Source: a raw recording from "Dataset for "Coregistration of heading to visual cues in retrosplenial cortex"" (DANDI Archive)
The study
The authors use two-photon calcium imaging in awake, head-fixed mice in a round, air-floated chamber with visual cues on its wall, and ask how retrosplenial cortex aligns the sense of heading with visual landmarks.

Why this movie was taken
It is one of many recordings made under different rotation conditions; nobody chose it for what it shows. Here a motor turns wall and floor around female mouse SKKS090; the wall pattern (stars and bars) repeats every 180 degrees. This is from the first rotation block, lit according to the protocol. Excitatory neurons express GCaMP6s (Slc17a7-Cre transgenic), brighter when calcium rises. One grey fluorescence panel, 1.36 µm per pixel, about 650 µm across. The excerpt has 150 frames, 0.4 s apart, 0 to 59.6 s, timed at the paper's 10 raw frames/s (the file states about 20). Full turns end at 7.9, 15.6, 23.3, 31.5, 39.1, 47.1 and 54.8 s; cue positions were not recorded. Four raw frames are averaged per frame, so brief changes are blurred; the picture is cropped, reduced and lightly smoothed, with fixed contrast. Sideways motion was corrected, but focus shifts remain. Orientation may be rotated or mirrored.

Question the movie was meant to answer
How, if at all, does activity of individual retrosplenial neurons relate to heading relative to the visual cues as the chamber turns?

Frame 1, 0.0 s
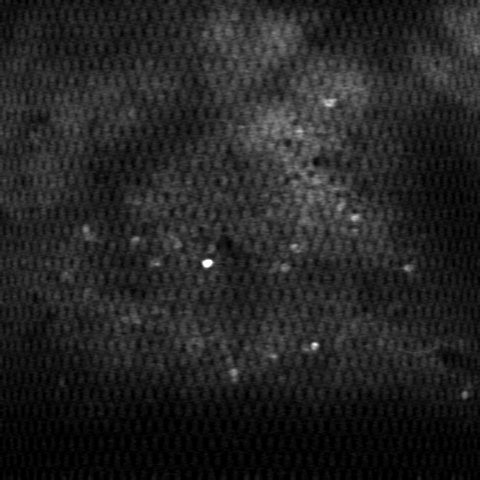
Retrosplenial cortex is where visual landmark signals, arriving largely from visual cortex, can meet the head-direction signal relayed from anterior thalamus. Its excitatory neurons carry GCaMP6s here, so a burst of spikes lets calcium into the soma and brightens it; from other work, the indicator rises over a few hundred milliseconds and takes a second or more to fade. Because the head is fixed while the chamber turns, the vestibular organs report no rotation, and vision is the main cue to changing heading. The wall pattern repeats every 180 degrees, so a neuron driven only by the cues should fire twice per roughly 8 s turn, whereas one firing once per turn would need something that separates the two identical halves.

At the start, activity looks sparse: about a dozen to fifteen somata stand above a diffuse glow of neuropil, the mesh of labelled dendrites and axons, and one cell saturates the display. That cell may be firing strongly or may simply hold excess indicator or resting calcium; only its later changes can tell. Small dark gaps in the neuropil are probably unlabelled or quiet cell bodies and vessels, and many silent neurons are probably hidden in the textured background. One frame cannot show tuning.

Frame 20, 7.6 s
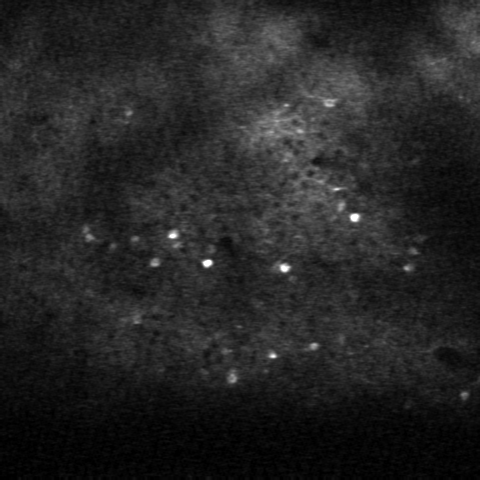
Over nearly one full turn, different neurons become active at different times, so the activity is staggered across the population. The mid-field neuron to one side of the saturated cell strengthens by 2.4 s and is very bright at 6.4 s. A lower neuron brightens by 4 s and fades by 7.6 s, while its neighbour, bright early on, dims. Another neuron near the saturated cell appears by 5.2 s, and one beside the bright neuropil surges by 6.4 s. Part of this is shared: at 6.0 s several cells step up together, including the mid-field neuron and the one beside the bright neuropil, and the neuropil brightens by about a tenth. The lower neuron and its neighbour do not join, so a focus shift or arousal lifting everything together cannot explain the whole pattern.

Such staggering is what heading-related firing would produce, but spontaneous bursts could look the same. Repetition at matching phases of later turns is needed. Slow GCaMP6s decay probably stretches each response. The saturated cell stays clipped, so its firing remains unknown.

The regular background texture in the first frame was mostly interference, not tissue; small dark gaps that probably mark quiet somata are clearer now.

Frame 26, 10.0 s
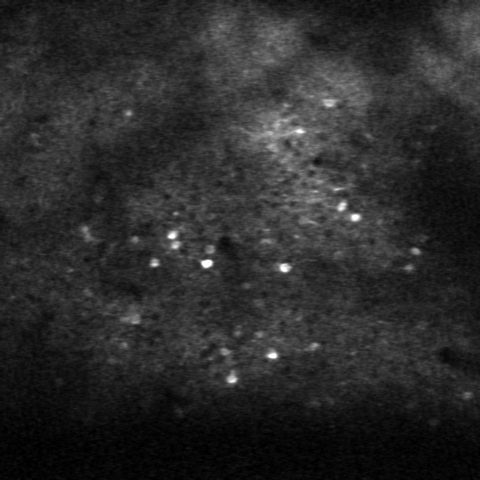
Early in the second turn, firing first passes between neurons and then many rise together. The bright mid-field neuron fades over about a second from 7.6 s, but the saturated cell and the one beside the bright neuropil dim slightly with it and all three recover by 10.0 s, so a small focus change probably adds to any pause in spiking. Meanwhile a small soma or process in the bright neuropil climbs from 8.4 s to a peak near 9.6 s. Then, between 9.6 and 10.0 s, the mid-field neuron rebounds and several others brighten at once: one beside the bright neuropil, one just below the upper neuron of the left-hand group, and others along the lower band.

The neuropil brightens by about a fifth in the same step, while its pattern of dark, probably quiet somata hardly changes. A calcium rise shared by many cells and their processes therefore explains this moment better than a new plane alone. Arousal, movement or a passing cue could drive it. Two strong neurons dim slightly instead, so the rise is not uniform, and the earlier argument against shared drive does not cover it. It falls about 2.1 s into the turn; recurrence at that phase, or half a turn later, would favour the cues.

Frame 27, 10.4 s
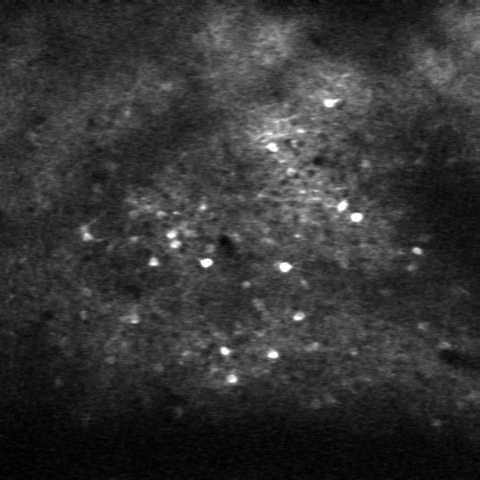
A calcium rise now sweeps the whole imaged patch of retrosplenial cortex, just as the brain begins to move along the focus axis. Within 0.8 s the neuropil reaches about one and a half times its resting brightness, and even the blurred, out-of-focus areas brighten by more than a third. A new plane alone would hardly lift every region together, so many neurons, or the axons that reach them, are probably firing; arousal or movement is a plausible cause.

Single cells are harder to read. A soma beside the bright neuropil and another midway between the mid-field neuron and the lower band go from almost invisible to bright within 0.4 s. The uppermost neuron and one in the lower band strengthen, and a cell at the far left shows thin processes. A strong spike burst could lift GCaMP6s this quickly. However, the small structure that peaked near 9.6 s has dimmed, faint cells near two edges have nearly vanished, and neuropil strands have changed their pattern, so a slightly different tissue plane is coming into view.

The shared rise at 10.0 s began before this change of plane, so it remains a candidate network event, although one occurrence cannot tie it to the cues.

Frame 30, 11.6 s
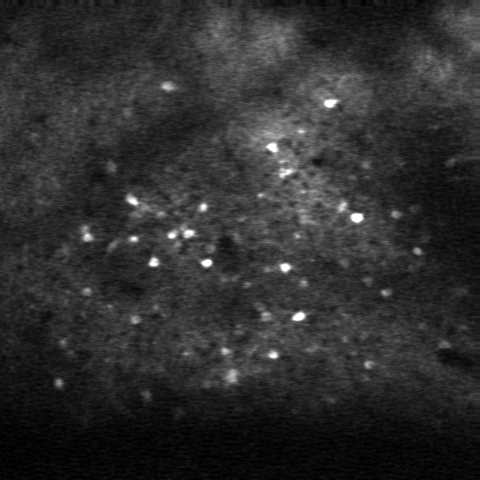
The shared calcium rise in retrosplenial cortex is fading while a different layer of tissue is in view. Brightness across the neuropil falls smoothly, from about half above rest at 10.8 s to about a third at 11.6 s, a pace that fits GCaMP6s losing calcium after a burst. The tissue pattern changed sharply by 10.8 s and then held nearly steady, so the brain probably stepped along the focus axis and stayed there.

Many changes in single cells belong to that step. In the left-hand group, the neuron just below the upper one loses half its brightness within 0.4 s and is nearly gone by 11.6 s, while a different soma appears beside the pair. The far-left cell loses its thin processes, the strands in the bright neuropil disappear, and a dark gap, probably a vessel, lengthens. Vessels do not report calcium, so that last change favours a new plane. Scattered faint somata emerge toward the edges.

The soma beside the bright neuropil stays bright, and the one between the mid-field neuron and the lower band strengthens. My earlier test was too generous: cells would also stay bright if the new plane simply persisted. Half a turn has nearly passed, but comparing phases is unsafe until the tissue returns to its earlier depth.

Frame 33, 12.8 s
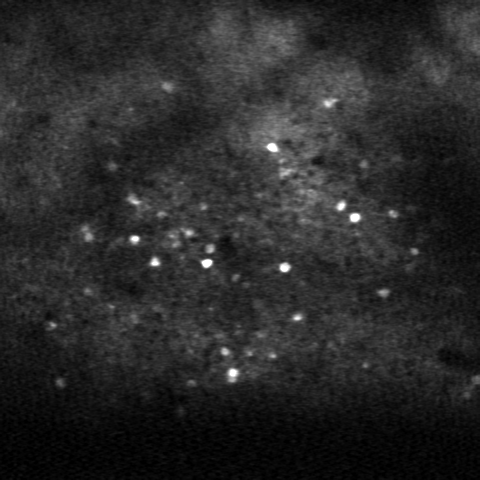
The imaged layer moves back toward its earlier depth as the shared calcium rise dies away, so firing and focus change together here. Over 12.0–12.8 s the pattern of dark somata in the neuropil becomes more like that before 10 s, and overall brightness keeps falling, as calcium clearance would produce.

The soma between the mid-field neuron and the lower band fades in steps over the full 1.2 s, as does the uppermost neuron on the side of the bright neuropil. That pace fits GCaMP6s clearing after firing stops, although the returning plane could also dim them. A close pair in the left-hand group, prominent while the other layer was in view, dims sharply by 12.8 s, more as a change of plane would do.

Between 12.4 and 12.8 s, the small soma beside a very bright cell at the edge of the neuropil, one lower-band neuron and a faint soma beside the central dark gap all brighten. An outlying lower neuron has also strengthened steadily since 11.6 s. These could be new spike bursts or cells recovered by the focus.

The chamber passed half a turn near 11.8 s; the phase half a turn after the 10.0 s rise comes near 13.9 s, so that test is still ahead.

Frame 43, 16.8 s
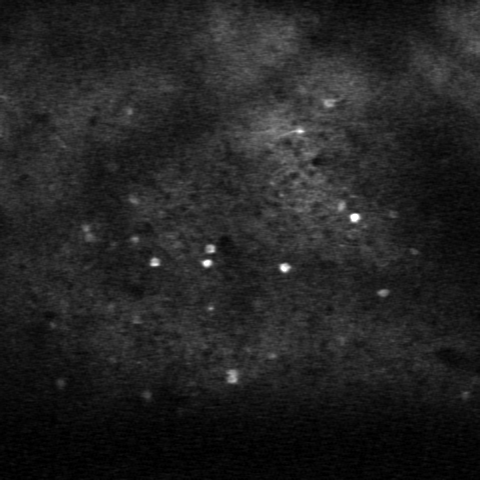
Retrosplenial activity is subsiding to its resting level, with a small focus change probably exaggerating one step. Between 13.6 and 14.0 s the bright soma within the neuropil and the small one beside the very bright cell each lose about half their brightness, and lower-band neurons dim with them. That is too fast and too shared for GCaMP6s clearance alone. The neuropil's pattern of dark somata changes little across this step, however, so any shift is slight; they look sharper afterwards mainly because interference fades. A thin process, probably a dendrite or axon, comes into view beside an upper soma.

Real firing changes are probably mixed in: the soma between the mid-field neuron and lower band keeps fading over several seconds, as calcium clearance would allow, and the outlying lower neuron, brightest near 13.6 s, also declines slowly. The mid-field neuron dips by 14.8 s and recovers by 15.6 s. A few somata stay bright throughout.

The half-turn test at 13.9 s brings no shared brightening, and the neuropil is back near its resting level, so it gives the cue explanation no support. It cannot exclude it either, because one missing response is weak evidence.

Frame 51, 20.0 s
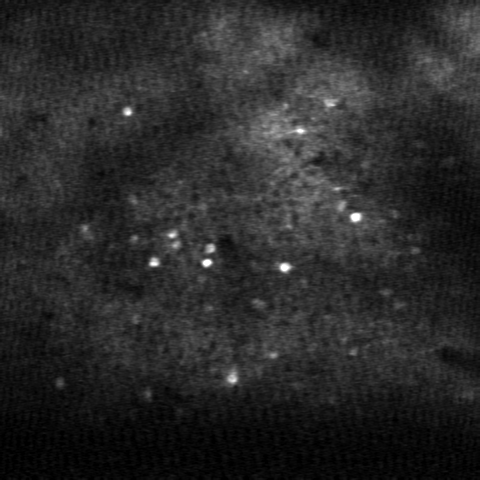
Staggered firing probably resumes in retrosplenial cortex, but a brief focus dip and a new shared rise overlap it. An isolated neuron well away from the others, beyond the left-hand group, first steps up near 18 s, then strengthens to become very bright by 19.6 s. A close pair near the dark central gap emerges faintly from 18.0 s; one member is bright by 19.6 s and the other gains by 20.0 s. Meanwhile, the neuron below and beyond the saturated cell fades gradually from about 17.2 s, at a pace calcium clearance allows.

At 19.2–19.6 s the saturated cell shrinks and loses over a third of its brightness, the mid-field neuron dims too, and both recover by 20.0 s. That is too quick for calcium to clear and return, so the brain probably moved along the focus axis, and some of the opposite rises may share that cause. At 20.0 s the neuropil brightens by about a sixth across the field, so a shared calcium rise is beginning, perhaps after a movement. Dark somata look blurred mainly because interference has returned.

The isolated neuron's rise spans roughly 3 to 4 s into the third turn. Cue-driven firing predicts another rise near 22.5–24 s; once-per-turn firing predicts one near 26.5–27.5 s.

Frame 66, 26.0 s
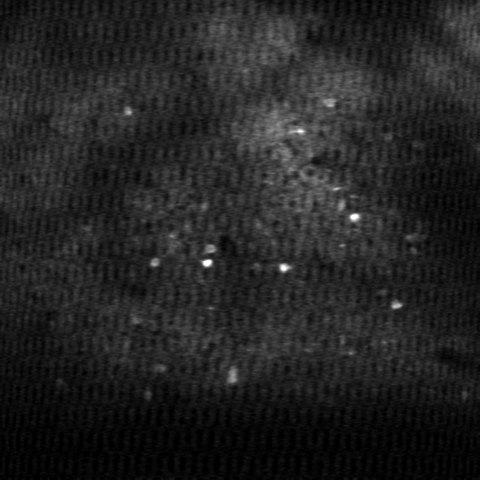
A shared calcium rise passes first, and staggered activity then continues among single retrosplenial neurons. The neuropil peaks at 20.4 s, about a quarter above rest, and settles within about two seconds while its pattern of dark somata stays steady, so network-wide firing explains it better than a new plane. Several cells join by 20.8 s, including the soma beside the very bright cell and a lower-band neuron, then decline by 22.0 s. The rise began near 20.0 s, about 1.5 s before the phase half a turn from the 10.0 s rise, so it is not a clear repeat.

Two neighbouring neurons beyond and below the mid-field neuron show the clearest individual change. The first is bright by 20.8 s; the second, faint at 20.8 s, overtakes it by 23.2 s and remains bright at 26.0 s while the first nearly disappears. This slow handover fits separate spike bursts with GCaMP6s decay between them, and could reflect different preferred headings, though one sequence cannot show that and slow focus drift could contribute.

The isolated neuron dims after 20.0 s and does not rise again near 22.5–24 s. That weakens a purely cue-driven explanation for it; the once-per-turn test is still ahead.

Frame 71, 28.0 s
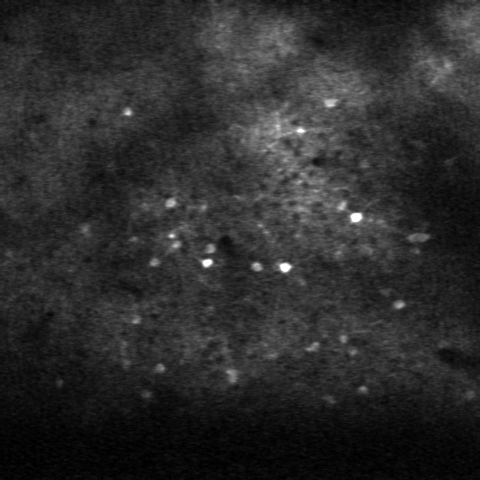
The isolated neuron fails its once-per-turn test: across 26.1–27.3 s, the phase of its earlier rise, it stays moderately bright without surging. With the missing half-turn rise, this makes its strong burst more likely a spontaneous or state-related event than reliable heading tuning, although one turn cannot rule out weak or variable tuning.

The mid-field neuron's dip at 26.8–27.2 s is probably a focus change, because the saturated cell shrinks and dims at the same moment, the very bright cell dims a little, and all recover by 28.4 s. By contrast, the neuron between the mid-field cell and the central dark gap, almost silent until about 25 s, emerges steadily and persists, as new firing would. The later member of the handover pair, bright until 27.6 s, weakens slightly by 28.0 s.

At 28.0 s many somata strengthen together and the neuropil brightens by more than a quarter, with its dark somata largely in place, so a shared calcium rise is the better reading, perhaps with movement or arousal. It comes 4.7 s into the turn. That matches neither the 10.0 s rise (2.1 s) nor its half-turn counterpart, but it lies close to the 20.0 s rise (4.4 s), one turn earlier. Another such rise near 36 s would be needed to suggest locking.

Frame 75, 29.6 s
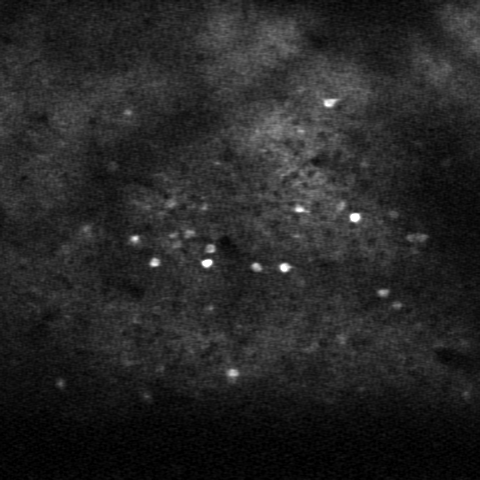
The handover pair swaps back: the first member, barely visible at 28.0 s, rises to bright by 28.8 s as the second fades. The first was also brightest near 13.6 s and again by 20.8 s, so its three peaks fall about two-thirds to three-quarters of the way through successive turns, with no clear rise half a turn between them. This is the best hint so far of once-per-turn, heading-related firing. It is still only a hint: the last two rises follow field-wide brightenings, and the outermost left-hand neuron, far away, brightens at almost the same times, so shared drive or a plane that favours both cells could produce the rhythm. The next match would come near 36.6 s; cue-driven firing predicts one near 32.8 s too.

A neuron at the lower edge of the bright neuropil, almost silent before, rises from 28.4 s and stays bright together with the outermost left-hand one, probably through new spike bursts. The isolated neuron and the upper left-hand one fade over a second or more, as calcium clearance allows. Neuropil brightness also falls smoothly to near its resting level by 29.6 s, so the shared calcium rise that began at 28.0 s lasted under two seconds.

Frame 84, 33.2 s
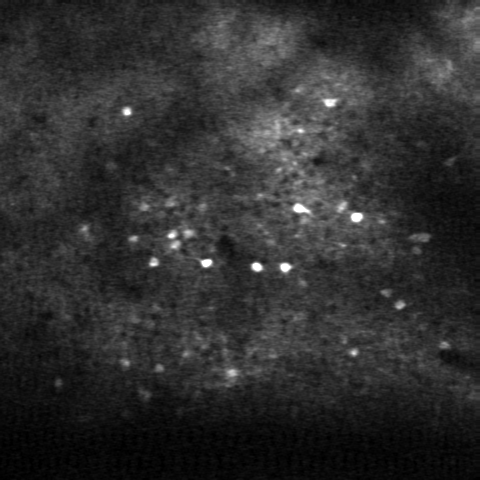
The handover pair strengthens the case for once-per-turn firing. Its first member fades over about a second and a half from 29.6 s, at a pace calcium clearance allows, and stays dim at 32.8 s, failing the half-turn, cue-driven prediction. The second, dim at 31.2 s, is bright from 32.0 s, near the start of the turn as at about 23.2 s. Both thus seem to recur in order about one turn apart, as neighbours with different preferred headings might. A depth shift locked to rotation could imitate this. The next rises should come near 36.6 s and 39–40 s.

The isolated neuron surges from about 31.6 s, roughly half a turn off its earlier phase, so its timing still looks irregular. The neuron at the lower edge of the bright neuropil steps up again around the turn's start and is saturated by 32.0 s, while the upper of the pair beside the central gap fades.

At 32.4 s the saturated and mid-field cells dim sharply together, then recover: a brief focus change, probably from movement. From 32.8 s the neuropil and left-hand somata brighten together, reaching over a third above rest by 33.2 s. The blurred deep glow brightens too, so a shared calcium rise is likely, with some change of plane beginning. It starts about 0.8 s earlier in its turn than the 10.0 s rise did.

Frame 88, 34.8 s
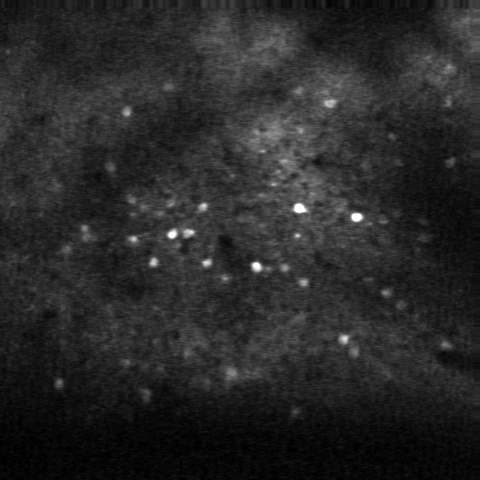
The shared calcium rise fades while the imaged layer of retrosplenial cortex shifts in depth, so exchanges between neighbours are hard to read as firing. Over 33.6–34.8 s the neuropil loses about half of its extra brightness, at a pace calcium clearance allows, but its pattern of dark somata departs clearly from that before 33 s. The central dark gap, probably a vessel, lengthens and then shortens, a process beside a bright central neuron seen at 33.6 s is lost by 34.0 s, and faint somata surface far apart while a left-hand soma gives way to a dark gap.

In the handover pair, the first member briefly overtakes the fading second by 34.0 s, then both dim by 34.8 s. A second close pair nearby changes hands between 34.0 and 34.8 s, as a focus change could produce. The first member's small rise comes over 2 s before the predicted 36.6 s, so it does not count as the expected repeat, and that test is still open.

The mid-field neuron declines slightly until 34.4 s, then loses half its brightness in one step at 34.8 s as the saturated cell also dips; that is too abrupt for calcium clearance and again points to focus. Its neighbour toward the gap stays bright.

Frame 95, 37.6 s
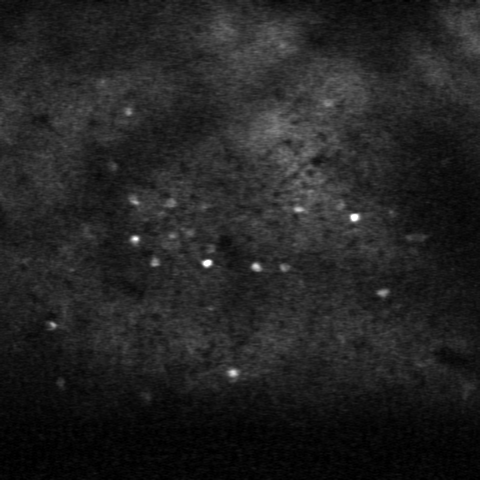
The handover pair's first member passes its once-per-turn test: it climbs from faint at 34.8 s to its brightest so far at 36.4 s, close to the predicted 36.6 s, then fades over seconds as calcium clearance allows, while the second stays dim. With peaks near 13.6, 21, 29 and 36.4 s, it has now recurred in four successive turns. Heading-related firing would do this. The outermost left-hand neuron and one far to the lower left brighten at the same time, though, so a focus shift or drive shared by distant cells remains a strong alternative.

The imaged layer does shift just before. Between 34.8 and 35.6 s a close pair in the left-hand group dims sharply, faint somata near the central gap disappear, and dark somata and a vessel-like gap regain their earlier arrangement. The saturated cell recovers from its dip in the same frames, so its return is probably focus, not a new burst.

From 35.6 s the plane is steadier, and slower changes can be trusted more. The neuron at the lower edge of the neuropil, bright since 28.8 s, fades over about two seconds, and the two neurons across the central gap fade with it, all at a pace calcium clearance allows. No field-wide rise comes near 36 s, so the shared rises at 20.0 and 28.0 s did not continue as a once-per-turn series.

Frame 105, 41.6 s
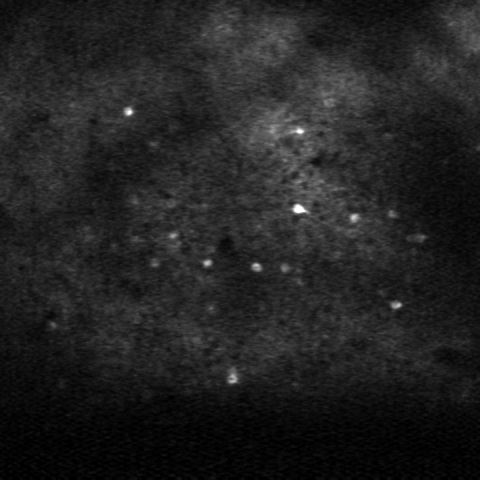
A familiar neuron fires again as the turn ends at 39.1 s. The soma at the lower edge of the bright neuropil, faded by 38.4 s, surges from 39.2 s and saturates by 40.8 s, with a short process, probably a dendrite, visible. It made a similar step near the previous turn's start, at about 31.2–32.0 s, which hints at once-per-turn firing, although its first rise at 28.4 s fits neither. The isolated neuron beyond the left-hand group also brightens again, stepping up from 39.6 s, and a neuron higher in the neuropil emerges by 40.4 s and strengthens.

The handover pair changes over: the first member fades from its 36.4 s peak and the second rises over 40.0–41.6 s. That is slightly later than the predicted 39–40 s, so its recurrence is approximate.

Left-hand somata fade over seconds, as calcium clearance allows. The neuron beside the central gap instead flickers by a third or more between single frames from 40.0 s, shrinking as it dims, which points to small focus changes rather than firing. The lowest bright soma gives way to an adjacent body. The opposite changes here may partly share that cause.

For the edge neuron, cue-driven firing predicts another rise near 43–44.5 s; once-per-turn firing predicts about 47–48.5 s.

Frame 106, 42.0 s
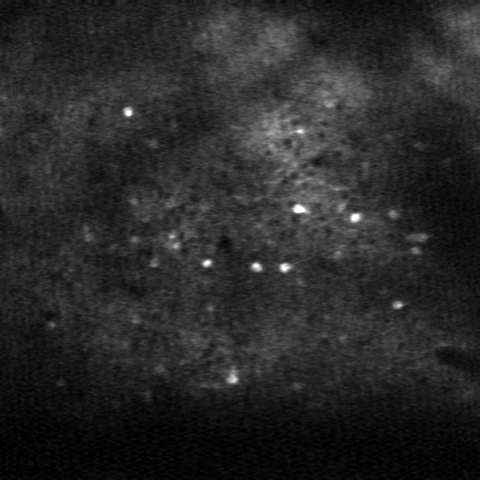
Another shared calcium rise begins as the imaged tissue comes back into focus. Within 0.4 s the neuropil brightens by about a fifth, including its blurred outer parts, and the farther of the two neurons across the central gap, apparently the mid-field neuron, goes from dim to very bright and shows a thin process. The neuron beyond the bright edge cell brightens strongly too. A spike burst could lift GCaMP6s this fast, and the field-wide glow suggests that many cells took part.

Focus still matters. These cells had dimmed or flickered over the preceding two seconds, so part of their jump is probably recovery. The neuron higher in the neuropil dims abruptly, faster than calcium usually clears, faint somata surface near the far edge and in the left-hand group, and a distant vessel-like gap darkens. The dark somata rearrange only modestly, so the step in depth is smaller than around 10.4 s. A movement that displaced the brain and raised arousal would explain both parts.

This rise comes 2.9 s into the turn, roughly 0.8 s later in phase than at 10.0 s, so it is at best a loose repeat. The edge neuron stays near saturation, so its firing cannot be followed; the half-turn test begins near 43 s and needs it to dim first.

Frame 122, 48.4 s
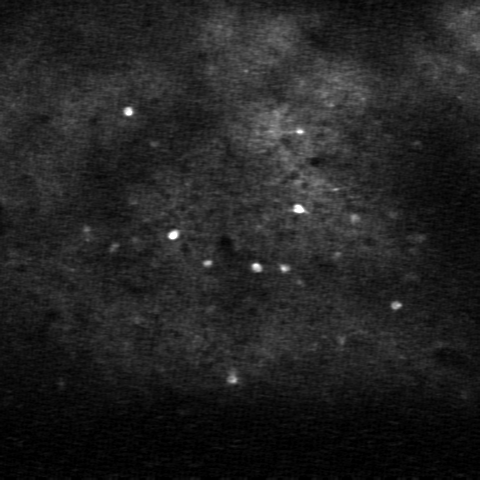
Retrosplenial firing looks staggered again after the shared rise fades by about 44 s. The longest response belongs to the isolated neuron, which climbs to saturation by 44.8 s and holds there until about 48 s, nearly half a turn, without following the rotation. The neuron beyond the edge cell fades to less than half over several seconds, as calcium clearance allows. The near-side neuron beside the central gap is bright by 43.2 s.

The edge neuron shows no separate half-turn rise at 43–44.5 s. It dims to its lowest near 46.8 s, then rebounds by 48.0 s, inside its once-per-turn window. It has now risen at the start of three successive turns, near 31.2–32.0, 39.2–40.8 and 47.2–48.0 s, which makes it the best candidate for heading-related firing, although clipping hides its full course.

A focus change again overlaps. At 48.0–48.4 s the near-side gap neuron shrinks and loses about half its brightness in under a second, and the mid-field neuron dims with it, while the upper left-hand pair member surges to saturation. Calcium clearance is too slow for that drop, so the surge and part of the edge neuron's rebound may reflect the plane. Cue-driven firing predicts a repeat of the left-hand surge near 51–52 s; once-per-turn firing, 55–56 s.

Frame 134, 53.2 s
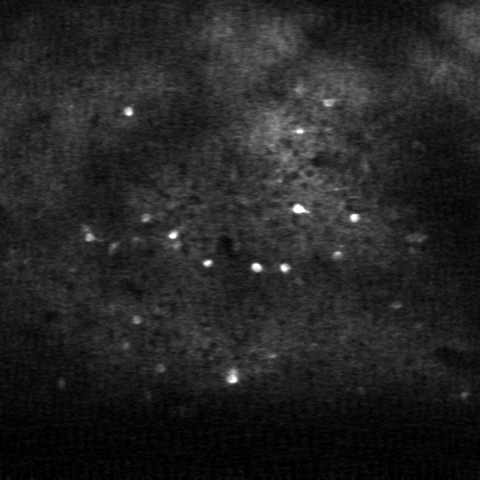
A modest shared calcium rise comes first, and then the imaged tissue dips out of focus and returns. By 49.2 s the neuropil is about a fifth brighter while its dark somata look as they did before 47 s, so the tissue has come back into its usual plane and the extra light is probably network firing. The edge neuron shows a long process, probably a dendrite, strands appear, and somata flanking the central gap recover. The upper left-hand neuron dims as a body beneath it emerges.

At 51.6–52.0 s the near-side gap neuron shrinks and dims again, the mid-field one follows, and the upper left-hand neuron brightens inside its predicted cue-driven window. All reverse by 52.8 s. Because this neuron was brightest during both focus dips, my earlier spike-burst reading of its 48.4 s surge now looks too confident, and the repeat cannot be credited to the cues.

The 49.2 s rise falls about 2.1 s into the turn, the same phase as at 10.0 s. No comparable field-wide rise has followed at the half-turn counterpart near 53.1 s; cells that are brighter by 53.2 s are mostly recovering focus.

The isolated neuron declines slowly from its plateau, and the outlying lower neuron fades over seconds; these are the better candidates for calcium clearance. The neuron beyond the edge cell, dim since about 47 s, recovers by 53.2 s.

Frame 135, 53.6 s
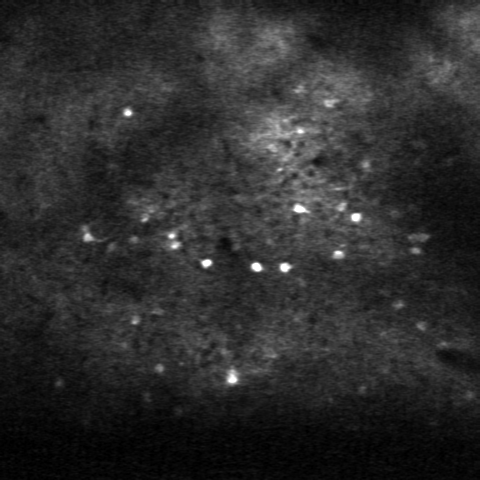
A large shared calcium rise begins just as the imaged layer starts another step in depth. Within 0.4 s the neuropil brightens by about a third across the whole field, including blurred areas, which a new plane alone would hardly do, so many neurons or their inputs are probably firing. It follows about a second after the focus dip at 51.6–52.4 s, as a movement that also raised arousal might produce.

Single cells cannot be separated from the step. Dark, probably quiet somata change their appearance in the bright neuropil and a distant vessel-like gap darkens; neither change needs calcium. The far-left cell shows a longer curved process, a faint soma surfaces between the edge neuron and the one beyond it, and another emerges near the far edge. In the left-hand pair, the upper member shrinks and dims as the body beneath brightens, the same exchange seen by 49.2 s.

The upper neuropil soma dims in the same step. Neurons flanking the central gap stay bright, but that cannot show ongoing firing.

This comes 6.5 s into the turn, about 0.5 s past the half-turn counterpart of 49.2 s. A cue response could recur that way, but movement linked to rotation could imitate it, and one pair of rises is weak evidence.

